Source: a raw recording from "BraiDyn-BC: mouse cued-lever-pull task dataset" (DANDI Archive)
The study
The dataset links wide-field calcium imaging of the mouse dorsal cortex to behaviour while water-restricted, head-fixed mice learn, over 15 sessions, to pull a lever with the right forelimb after a tone for water. The same mice were also imaged at rest and, after training, under anaesthesia during sensory stimulation.

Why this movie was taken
It is one of many recordings, not chosen for what it shows. Awake resting state after training day 7, animal satiated: no tones or rewards, lever free to pull. Male VGluT1-Cre::Ai162 mouse VG1-GC#78, 205 days old. GCaMP6s in excitatory neurons reports population calcium through the intact skull, not single cells. Olfactory bulbs top, visual cortex bottom, left hemisphere left. Left panel: blue-excited fluorescence, fixed contrast. Right panel: blue minus violet dF/F against each pixel's 25th percentile in this clip, -6.1% (black) to +29.4% (white); some blood-flow signal remains on vessels. 199 frames, 0-59.4 s, each averaging 9 raw frames (about 0.3 s). No spatial scale. Sensors logged lever pulling at 0.4, 2.2-2.5, 4.2, 7.7-11.4, 18.5-19.4, 24.9-25.1, 30.6-37.5, 38.6-39.2, 42.4-42.7, 44.7-46.1, 48.1, 53.0, 56.0-56.4, 57.8-59.0 s; no licks; strongest body movement 32-34 and 58-60 s.

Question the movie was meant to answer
How does activity across the dorsal cortex vary at rest, and does it relate to spontaneous movement and lever pulling?

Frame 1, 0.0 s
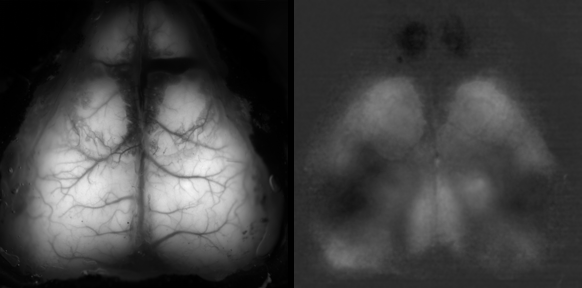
The excitatory neurons of this mouse's dorsal cortex carry GCaMP6s, which brightens as calcium enters during spiking and synaptic drive. Each pixel therefore pools many cells and their processes. Frontal motor areas lie behind the olfactory bulbs, somatosensory cortex lies lateral and central, retrosplenial cortex flanks the posterior midline, and visual cortex lies behind and to the side. Callosal and thalamic connections usually make the two hemispheres fluctuate together, while arousal and movement modulate large territories at once. With no tone or reward and a sated animal, the recording asks how much of this ongoing activity accompanies self-initiated movements and pulls.

At the start the cortex is moderately and unevenly active. Both frontal motor regions, their anterolateral flanks and the paired retrosplenial strips sit above their own low baselines, while lateral somatosensory cortex, probably including the barrel fields, is quiet, most clearly on the left. Symmetry is incomplete: a patch beside right retrosplenial cortex, probably trunk or hindlimb somatosensory or posterior parietal cortex, is raised, as is the left posterolateral visual margin. The first logged pull comes at 0.4 s, so the frontal signal could include preparation, but GCaMP6s decays slowly and earlier activity may linger; one frame cannot separate these.

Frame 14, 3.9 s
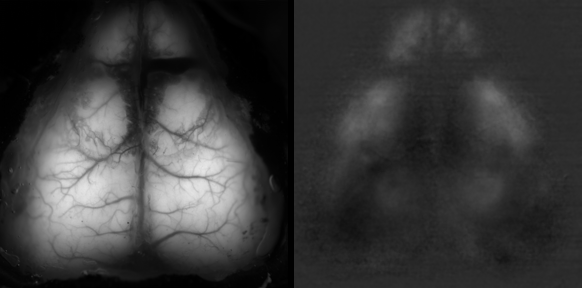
Excitatory activity passes through a brief cortex-wide trough and re-forms in a different network. By 1.2 s, retrosplenial and medial frontal neurons have quieted while anterolateral frontal areas stay active. By 1.8 s nearly all cortex is low, a synchronous drop that suggests shared withdrawal of drive, though residual blood-flow signal may deepen it.

By 2.7 s, just after the 2.2-2.5 s pull, activity rebounds over posterior cortex, peaking in paired medial parietal foci, probably hindlimb or trunk somatosensory cortex. The right patch noted earlier thus has a left partner. This bilateral pattern fits postural movement or sensory feedback better than a purely right-forelimb command. The olfactory bulbs also brighten, strongest at 3.3 s, possibly from mitral and tufted cells driven by sniffing, which was not measured here.

At 3.9 s the parietal foci have faded and both anterolateral frontal areas rise again, shortly before the 4.2 s pull. Preparation or facial movement could explain this; one such pairing cannot decide.

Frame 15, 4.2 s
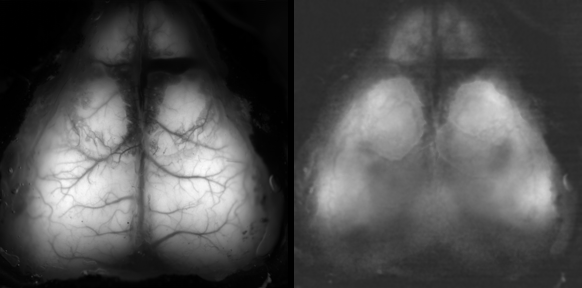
Excitatory neurons across both hemispheres are recruited almost together, within one 0.3 s step at the logged 4.2 s pull. The frontal activity that was anterolateral at 3.9 s now fills the motor areas on both sides. The lateral somatosensory cortex, quiet a moment ago and probably including the barrel fields, becomes equally bright. Retrosplenial cortex rises modestly, while posterior visual cortex stays low, so this is not a uniform cortical surge.

The pairing of motor and barrel cortex suggests whisking or facial movement accompanying the pull, with sensory feedback and arousal widening the response; whisking was not measured here. A patch between these territories, probably forelimb somatosensory cortex, remains comparatively dim, clearest on the right. Strong symmetry further argues against an isolated right-forelimb command. Frame averaging hides whether motor or sensory cortex led. The crisp frontal borders follow vessels and bone, so they need not be functional boundaries.

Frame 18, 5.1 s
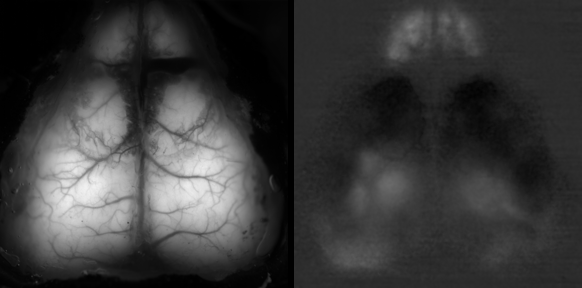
Excitatory activity shifts from front to back as the pull-associated surge collapses. By 4.5 s the motor and lateral somatosensory areas have lost much of their signal while medial parietal cortex has risen. By 5.1 s the frontal areas lie below their own baselines. A fall this quick is striking for slow-decaying GCaMP6s. It suggests spiking stopped abruptly, perhaps through local inhibition and lost thalamic drive, but uncorrected blood-flow absorption may deepen the undershoot.

The paired parietal foci now stand out mainly because they fade less than the cortex in front. The left resolves into a round focus with smaller lateral and anterior spots, possibly limb somatosensory cortex opposite the pulling forelimb; the right is broader. Similar foci followed the previous pull, which fits postural or limb feedback, though spontaneous alternation between networks remains possible. Posterior visual cortex brightens modestly, more on the left. The olfactory bulbs stay active throughout, so their drive is at least partly independent of the cortical drop.

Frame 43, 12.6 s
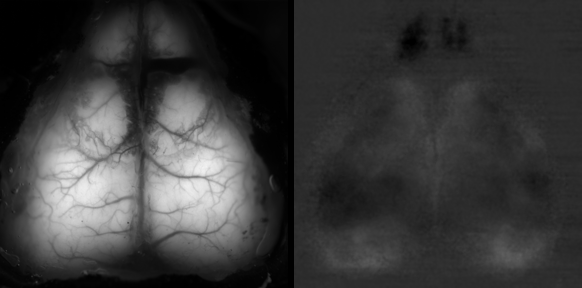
Excitatory cortex opens the long 7.7-11.4 s pull with a brief motor-lateral burst, then cycles through several network states rather than holding one motor pattern. By 6.3 s, before the pull, lateral and posterior areas recover on both sides. At 7.5 s medial frontal and posterolateral cortex are active around dim paired central patches, probably limb somatosensory cortex.

At 7.8 s both frontal motor areas and lateral somatosensory cortex jump to about 14% together, and the frontal part is gone by 8.1 s with the lever still pulled. This resembles the 4.2 s surge, so whisking, facial movement or arousal around pull onset could drive it again; sustained pulling does not sustain it.

At 9.0 s anterolateral frontal, lateral somatosensory and visual areas lie below baseline while medial parietal and midline cortex are spared. Reduced spiking is likely, but residual blood absorption could deepen the drop. Frontal areas recover at 9.9-10.5 s, still within the pull, then fade.

The olfactory bulbs are brightest at 7.2-7.8 s and peak again at 10.2 s, perhaps tracking sniffing bouts. By 12.6 s, after release, most cortex is near baseline, lateral somatosensory areas are low and both visual areas rise modestly.

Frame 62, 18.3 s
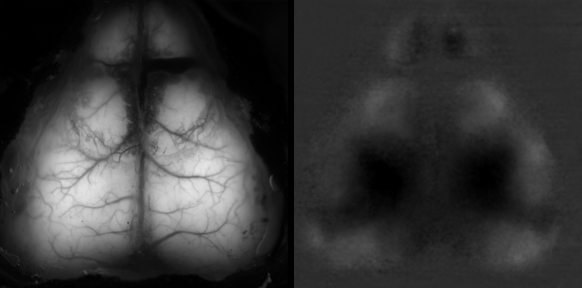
Excitatory cortex produces two anterolateral frontal surges with no lever movement logged. At 13.5 s, medial frontal and lateral somatosensory areas rise modestly, then activity shifts posteriorly. At 16.2 s both anterolateral frontal areas flare briefly. At 17.4 s a stronger surge recruits both frontal motor areas and their flanks, continuing along the anterior lateral somatosensory cortex. Most of this has faded by 18.3 s, just before the 18.5 s pull. It could be preparatory, but its early decline and symmetry fit facial or postural movement, or an arousal fluctuation, at least as well. Unlike the 4.2 s burst, it barely reaches the probable barrel fields (about 5% against 19%), so it is a related but narrower recruitment.

Paired central-parietal territories, probably limb and trunk somatosensory cortex, instead fall deeply. They are already below baseline from 15.9 s, before either frontal surge, so blood flow following the surges cannot have started the decline; reduced sensory drive or local inhibition may contribute, with blood absorption deepening it later.

The olfactory bulbs stay bright from 14.4 to 17.1 s, then fade as frontal cortex surges, again showing partly separate drive.

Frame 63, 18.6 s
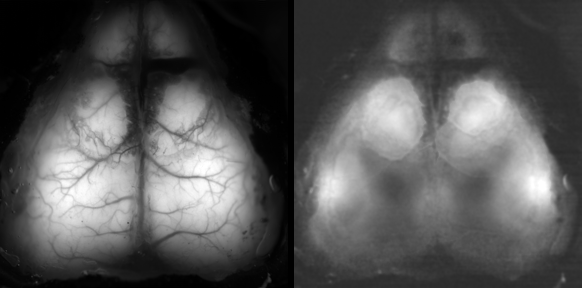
Excitatory neurons in both hemispheres are recruited again within one 0.3 s step as the 18.5 s pull begins, too fast for a blood-flow response. The 17.4 s surge had largely faded, so this is a second burst rather than a continuous preparatory ramp, though preparation shorter than a frame would be hidden.

Both frontal motor territories join lateral somatosensory foci, probably whisker or other face areas. The strongest focus is on the right, the same side as the pulling forelimb, favouring facial movement and arousal over limb feedback alone. The left frontal field extends further back than the right, which could include contralateral forelimb motor cortex, but the sharp edges follow vessels and bone, and slight brain movement could accentuate them.

The central-parietal patches rebound from their deep trough yet stay dimmer than their surroundings, suggesting that broad excitation adds to a regional pattern. Midline retrosplenial cortex and the olfactory bulbs rise modestly; visual cortex joins only weakly.

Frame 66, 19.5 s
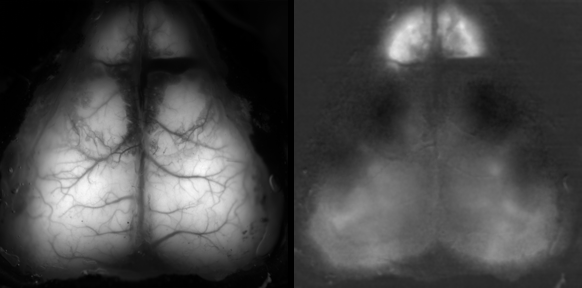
The motor and lateral somatosensory burst collapses while the 18.5-19.4 s pull is still in progress, so this population activity accompanies the start of this pull rather than sustained holding. Frontal excitatory signal halves by 18.9 s, when activity is nearly even across cortex, then sinks below baseline anterolaterally by 19.5 s; lateral somatosensory cortex fades more slowly. Reduced spiking, perhaps through inhibition and lost thalamic drive, probably starts the fall; blood absorption following the 17.4 and 18.6 s bursts may deepen it.

Parietal and visual areas stay moderately active, and the formerly dim central-parietal patches keep rising until 19.2 s and blend into them. Small foci on both sides, probably limb or posterior barrel cortex, fit sensory feedback. This repeats the front-to-back shift after the 4.2 s pull, with broader posterior activity.

The olfactory bulbs climb steadily as frontal cortex falls, reaching about 20% by 19.5 s, below their 7.5 s peak. Mitral and tufted cells driven by a sniffing bout could explain this, though breathing was not measured here.

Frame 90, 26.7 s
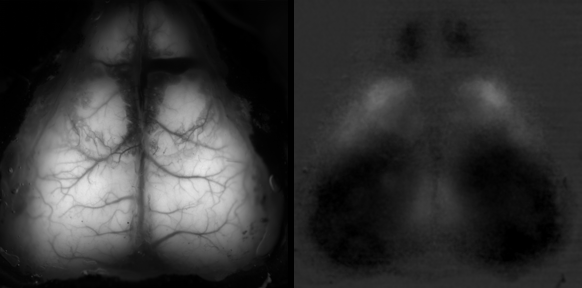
Excitatory cortex swings between two opposed states, and a motor-lateral burst interrupts the cycle exactly when the lever moves. As the post-pull posterior activity fades, the olfactory bulbs stay bright to 20.7 s but drop below baseline by 21.9 s, when central somatosensory areas sink and frontal areas rise modestly. Limb-region patches recover by 23.1 s; by 24.3 s bulb and posterior cortex are high and frontal cortex low, as at 19.5 s.

At 24.9 s, with the 24.9-25.1 s pull, both frontal motor areas jump from below baseline to about 14% within one 0.3 s step, joined by lateral somatosensory cortex. The central-parietal patches stay out at first and fill in by 25.2 s; the frontal signal is nearly gone by 25.5 s. Whisking, facial movement or arousal around the pull could drive this, with limb feedback following.

At 26.7 s the opposed pattern is strong: both anterolateral frontal areas are raised while somatosensory and visual cortex fall deeply, sparing retrosplenial strips. Fluctuating arousal or sniffing bouts, neither measured here, could pace the swings. Residual blood absorption may deepen the troughs but less easily explains the simultaneous frontal rise. The bulbs here follow posterior cortex more closely than frontal cortex.

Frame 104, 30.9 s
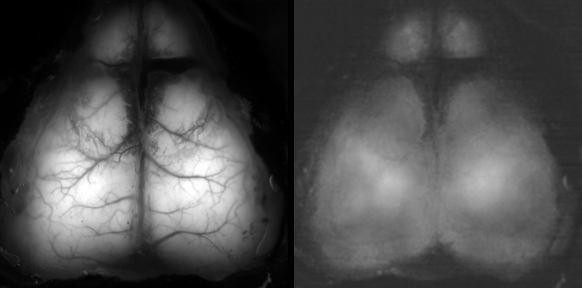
Excitatory cortex climbs out of its deep trough in stages and enters the long 30.6-37.5 s pull broadly active. At 27.3 s the suppression has contracted to paired central and lateral somatosensory territories, while medial frontal, retrosplenial and medial visual areas recover first. By 28.2 s the central areas have rebounded too, so their silencing was brief.

Both frontal motor areas then stay moderately active, at 6-11% from 27.3 s on, without building toward the pull. What grows from 29.1 to 30.3 s is lateral and probable forelimb somatosensory cortex, before the lever is logged as moving. No abrupt motor-lateral burst marks this onset, unlike 18.6 s. The slow recruitment could include preparation or unlogged limb movement, although whisking or rising arousal would fit its symmetry equally well.

At 30.9 s, just after pull onset, paired medial somatosensory foci, probably hindlimb or trunk, become strongest. The left also extends anterolaterally, perhaps into forelimb cortex. Limb and postural feedback is a likely source. Frontal cortex is still above baseline. The olfactory bulbs rise alongside, again suggesting a shared state or sniffing.

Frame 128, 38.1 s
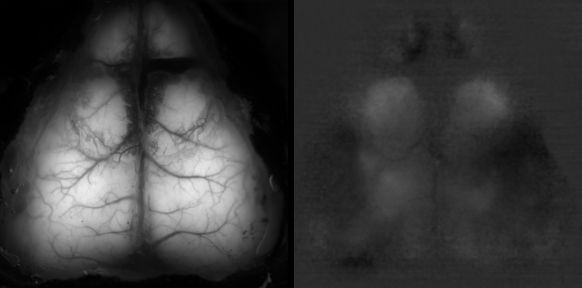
The mouse's limb and trunk somatosensory cortex enters its strongest, most sustained activation so far during the 32-34 s peak in body movement. Paired medial foci, probably hindlimb or trunk, hold 20-29% from 31.2 to 35.4 s, with anterolateral arms probably in forelimb cortex. Continuing proprioceptive and tactile input, amplified by arousal, could sustain this; bilateral strength favours whole-body effort over right-forelimb pulling alone. Adjacent lateral fields, probably barrel cortex, stay much dimmer, so whisker input is not a sufficient explanation.

Frontal motor signal falls to about baseline by 32.1 s, so sustained movement accompanies posterior rather than frontal activation. Bright vessels at 33.3 s reveal residual blood or motion signal, but cannot easily account for the broad paired foci. By 35.7 s, with the lever still logged as pulled, the foci wane, visual cortex dominates and frontal areas partly recover, and the bulbs drop briefly below baseline.

At 37.2 s, just before release, both frontal motor areas and probable barrel cortex burst from about 6% to over 20% in one 0.3 s step, one of the strongest surges so far. It falls within 0.6 s. A burst this late in a pull fits a release movement, whisking or arousal better than a pull command. By 38.1 s posterior activity and the bulbs have collapsed and only weak frontal and parietal signal remains.

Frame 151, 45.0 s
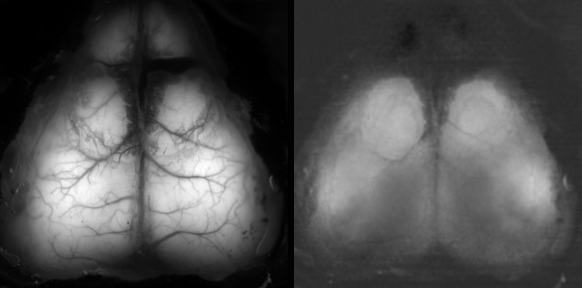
Excitatory cortex repeats its two movement-related patterns, parietal around two pulls and motor-lateral at the start of another. After a trough at 38.4 s, the paired medial limb or trunk foci and their anterolateral arms return during the 38.6-39.2 s pull and peak at 39.6 s with posterior cortex and the olfactory bulbs, fitting limb and postural feedback. By 40.5 s the foci remain the main cortical signal, strongest on the right, so a right-forelimb signal alone cannot explain them.

At 41.4 s visual cortex falls deeply on both sides while frontal and lateral somatosensory areas rise. Blood absorption following the posterior activity could deepen that trough. Frontal and retrosplenial cortex are already active at 41.7 s, before the 42.4-42.7 s pull, and do not jump with it. Probable limb cortex then rises to about 12% at 42.9 s, a modest version of the parietal pattern, while retrosplenial cortex quiets.

At 44.7 s, as the 44.7-46.1 s pull begins, motor and probable barrel areas surge bilaterally within one 0.3 s step and stay high at 45.0 s around dimmer parietal cortex, as at 4.2 and 18.6 s. Whisking and arousal remain likely contributors. The bulbs stay low, so this surge does not require strong bulb activation.

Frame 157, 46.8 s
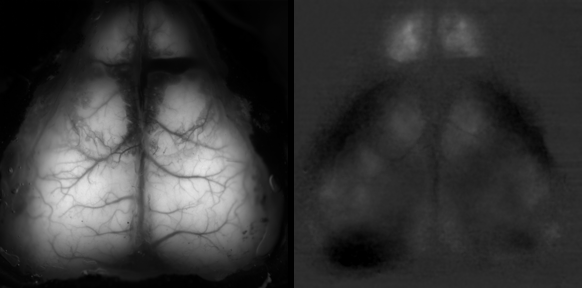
Excitatory cortex fires two motor-lateral bursts around this pull rather than one. The first has largely collapsed by 45.3 s with the lever still logged as pulled. Both frontal motor areas and lateral somatosensory cortex, probably barrel fields, are re-recruited at 45.9-46.2 s, as the pull ends at 46.1 s. With the late burst of the previous long pull, this shows that such bursts can mark release as well as onset; repeated whisking, postural adjustment or arousal fits better than a pull command.

Central-parietal patches stay comparatively dim, while retrosplenial cortex joins at 46.2 s. By 46.8 s most cortex is near baseline and anterolateral margins are below it, with no parietal rebound, so the front-to-back sequence is not obligatory. Such rapid falls are surprising for GCaMP6s; brain movement is too slight to explain them, but imperfect blood correction may deepen them.

Left visual cortex is low from 45.3 s and deepest at 46.8 s, perhaps from reduced local drive plus blood absorption. The olfactory bulbs brighten from 46.5 s as cortex quiets, possibly with sniffing, as at 19.5 s.

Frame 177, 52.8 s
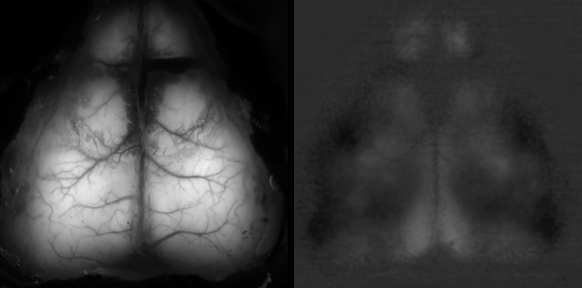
Excitatory cortex fires a brief motor-lateral burst with the 48.1 s pull, then builds a slower frontal surge with no logged pull. By 47.7 s frontal motor areas are weakly active, with a right lateral focus, probably barrel or other face cortex, while retrosplenial, parietal and visual cortex are deeply suppressed. At 48.0-48.3 s both frontal areas jump to about 16% and both lateral foci to 10-15%, and retrosplenial cortex joins. The onset fits a shared drive with whisking or facial movement, and it arises out of suppressed cortex. By 48.9 s nearly all cortex is low again.

From 49.8 s both frontal areas rise step by step to about 13%; the lateral somatosensory foci and retrosplenial cortex join only at 50.7 s, while the olfactory bulbs lie below baseline. This staged recruitment is unlike the abrupt burst at the pull, so posture, whisking or a drift in arousal could each drive it. Visual cortex stays low apart from a rise at 48.3 s, suggesting sustained loss of drive, possibly deepened by blood absorption.

By 51.9 s the surge has collapsed into modest somatosensory activity, including a left medial focus, probably limb cortex. At 52.8 s retrosplenial strips dominate and the bulbs recover. The weak frontal signal gives little sign of preparation for the 53.0 s pull.

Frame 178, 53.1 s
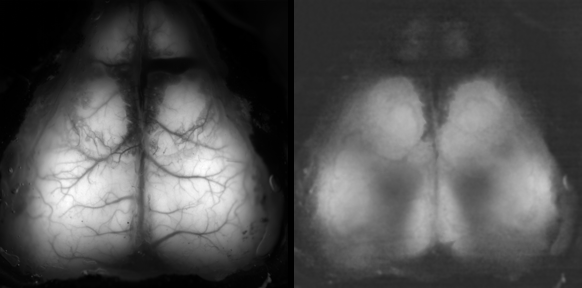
Excitatory neurons in both hemispheres are recruited within one 0.3 s step around the brief 53.0 s pull, again without a visible ramp beforehand. Both frontal motor areas and lateral somatosensory cortex, probably barrel fields, jump from near or below baseline, as at 4.2 and 18.6 s. Such abruptness fits a shared thalamic or arousal-related drive with whisking or other facial movement; the bilateral pattern is broader than a right-forelimb command would need.

Retrosplenial cortex now joins almost as strongly, more than in the earlier pull-onset bursts. It was already the most active territory at 52.8 s, so the surge probably adds to a network already engaged. Central-parietal patches rise too but stay dimmest between these fields, supporting broad excitation over a regional pattern. Visual cortex responds weakly, and the olfactory bulbs do not rise at this moment, so they are not recruited with the first step. The brain shows no measurable shift here, so movement does not account for the broad symmetric rise.

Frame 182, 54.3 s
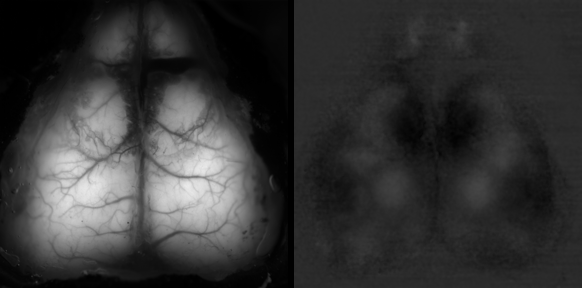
The motor, barrel and retrosplenial surge drains away within about a second of the brief 53.0 s pull, leaving limb somatosensory cortex as the most active territory. At 53.4 s frontal signal is already falling while visual cortex and the central-parietal patches fill in. By 53.7 s paired foci, probably forelimb cortex, stand out, strongest on the right. By 54.0 s the most prominent sites are medial foci, probably hindlimb or trunk, within an arc reaching anterolateral frontal cortex.

These medial foci occupy the patches that were dimmest at 53.1 s. Their own signal rises only modestly, peaking near 11% at 53.4 s, and they dominate later because they fade more slowly than the cortex around them. A peak one step after the motor surge fits proprioceptive and postural feedback, although a spontaneous posterior-going wave could look similar. By 54.3 s the foci are faint, and medial frontal and lateral somatosensory areas lie below baseline, from reduced spiking and perhaps blood absorption.

The olfactory bulbs brighten at 53.4 s, one step after the cortical surge, so they may follow the same drive with a delay, or reflect sniffing.

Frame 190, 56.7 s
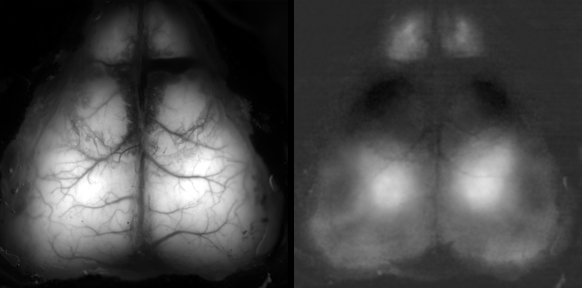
Excitatory cortex swings from an anterolateral frontal state to strong limb and trunk somatosensory activation around the 56.0-56.4 s pull. After nearly all cortex falls low at 54.6 s, both anterolateral frontal areas rise by 55.2 s, with a right visual focus later joined by a weaker left one. Frontal activity has largely faded by 55.8 s, so if it is preparatory it does not ramp into the pull; facial movement or an internal-state change could also explain it.

The paired medial foci, probably hindlimb or trunk, re-emerge faintly at 55.8 s, just before logged lever movement. They dominate at 56.4 s and strengthen by 56.7 s, with anterolateral arms probably in forelimb cortex. Postural adjustment before the pull, then limb feedback, fits this order. Anterolateral frontal cortex meanwhile sinks below baseline, perhaps through inhibition plus blood absorption.

The olfactory bulbs, low during the frontal activity, brighten with parietal cortex, supporting a shared state or sniffing. No motor-barrel surge occurs: both territories stay within a few percent of baseline from 55.8 to 56.4 s, so this pull starts with limb cortex alone, much as at 30.6 and 38.6 s.

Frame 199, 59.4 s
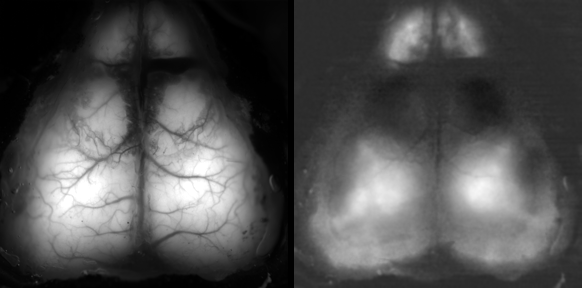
Limb and trunk somatosensory cortex holds a sustained bilateral activation through the second peak in body movement, as at 32-34 s. The paired medial foci, probably hindlimb or trunk, are already strong at 57.0-57.6 s, between pulls, and peak around 58.2-58.8 s during the 57.8-59.0 s pull. The probable forelimb arms weaken at 57.6 s and return by 58.2 s. Continuous proprioceptive and tactile input from whole-body movement, amplified by arousal, explains this better than lever pulling alone.

Activity also spreads posterolaterally, and by 59.4 s a separate left spot, perhaps trunk or posterior barrel cortex, stands out as the main left focus softens. Visual cortex rises and the olfactory bulbs stay bright, fitting arousal and possibly sniffing.

Frontal motor areas remain below baseline, easing only partly at 57.6 s and after 58.5 s. Vigorous movement therefore need not raise their population signal; inhibition may contribute, though uncorrected blood absorption could deepen so long a trough. Bright midline vessels at 58.5 s show that some contamination remains.

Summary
Excitatory neurons of the dorsal cortex pool spiking and synaptic drive into the GCaMP6s signal, and matching areas of the two hemispheres fluctuated almost identically. Activity moved among recurring regional states rather than rising and falling uniformly.

In one state, frontal motor and lateral somatosensory cortex, probably barrel fields, surged together within one or two 0.3 s steps (4.2, 7.8, 18.6, 24.9, 37.2, 44.7, 45.9-46.2, 48.0, 53.1 s), reaching 12-24% and falling within about a second. Narrower frontal surges came without logged lever movement at 17.4 and, more gradually, at 49.8-50.7 s.

In another, paired medial parietal foci, probably hindlimb or trunk cortex, became active with anterolateral arms, probably forelimb cortex. These appeared around the pulls at 2.7, 30.9, 39.3 and 56.4 s and were strongest around the movement peaks (31.2-35.4 and 57.0-59.4 s).

Between them, anterolateral frontal areas rose while somatosensory and visual cortex fell (26.7 s), retrosplenial strips dominated (52.8 s), or most cortex fell low (1.8, 49.2, 54.6 s). Shared thalamic drive, arousal and sensory feedback probably shaped these states, with residual blood signal deepening some troughs.

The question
The movie answers partly. Resting activity varies regionally, symmetrically and within fractions of a second. Limb and trunk cortex follows body movement: across 2 s bins its signal correlates with the load sensor (r = 0.87; 0.61 without the two movement peaks), while frontal motor cortex does not (r = -0.30). Another resting mouse (0.74 and 0.06) and this mouse in the task (0.83 and -0.21) show the same contrast. Limb somatosensory areas also best distinguish moving from resting in locomoting mice [PMC10986998].

Pull onset is related to the motor-lateral surge, but not one to one. Seven of fourteen bouts began within 0.3 s of an abrupt frontal surge (4.2, 7.7, 18.5, 24.9, 44.7, 48.1, 53.0 s); shifting the pull times through the clip gives 1.6 on average and never more than four. Six others (2.2, 30.6, 38.6, 42.4, 56.0, 57.8 s) lacked a surge and came with parietal activity. Surges also occurred late in pulls (37.2, 45.9 s) or without one (17.4 s). No frontal rise was a reliable ramp, and causality cannot be tested.

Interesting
1. Frontal motor cortex stayed near or below baseline during vigorous movement (32.1 s; 57.0-59.4 s) while limb cortex was strongly active. Frontal inhibition or subcortical control of movement could explain this. I am confident of the pattern, but not that spiking fell. Test with frontal electrophysiology, a haemodynamic control in GFP mice and limb video.

2. The motor-lateral surges are brief, large and symmetric, and some came with little body movement (44.7, 48.0, 53.1 s). Whisking or arousal could drive them; whisker motor and barrel cortex do excite each other and start whisking [PMC5196025]. An alternative is epileptiform discharge, which in some other GCaMP6 lines is also brief, symmetric, above 10% and strongest in frontal, motor and somatosensory cortex [PMC5604087]. The link to pulls favours behaviour, although a discharge could itself move the limb. Confidence in the cause is low. Record local field potentials with face and whisker video.

3. The olfactory bulbs fluctuated strongly, usually with posterior cortex (r = 0.61 with visual, 0.50 with parietal, -0.26 with frontal motor cortex) and with body movement (r = 0.67), but sometimes apart (46.5 s). Sniffing, perhaps locked to arousal, could drive mitral and tufted cells. Confidence is moderate for the coupling and low for the cause. Record respiration and pupil, then block the nostrils.

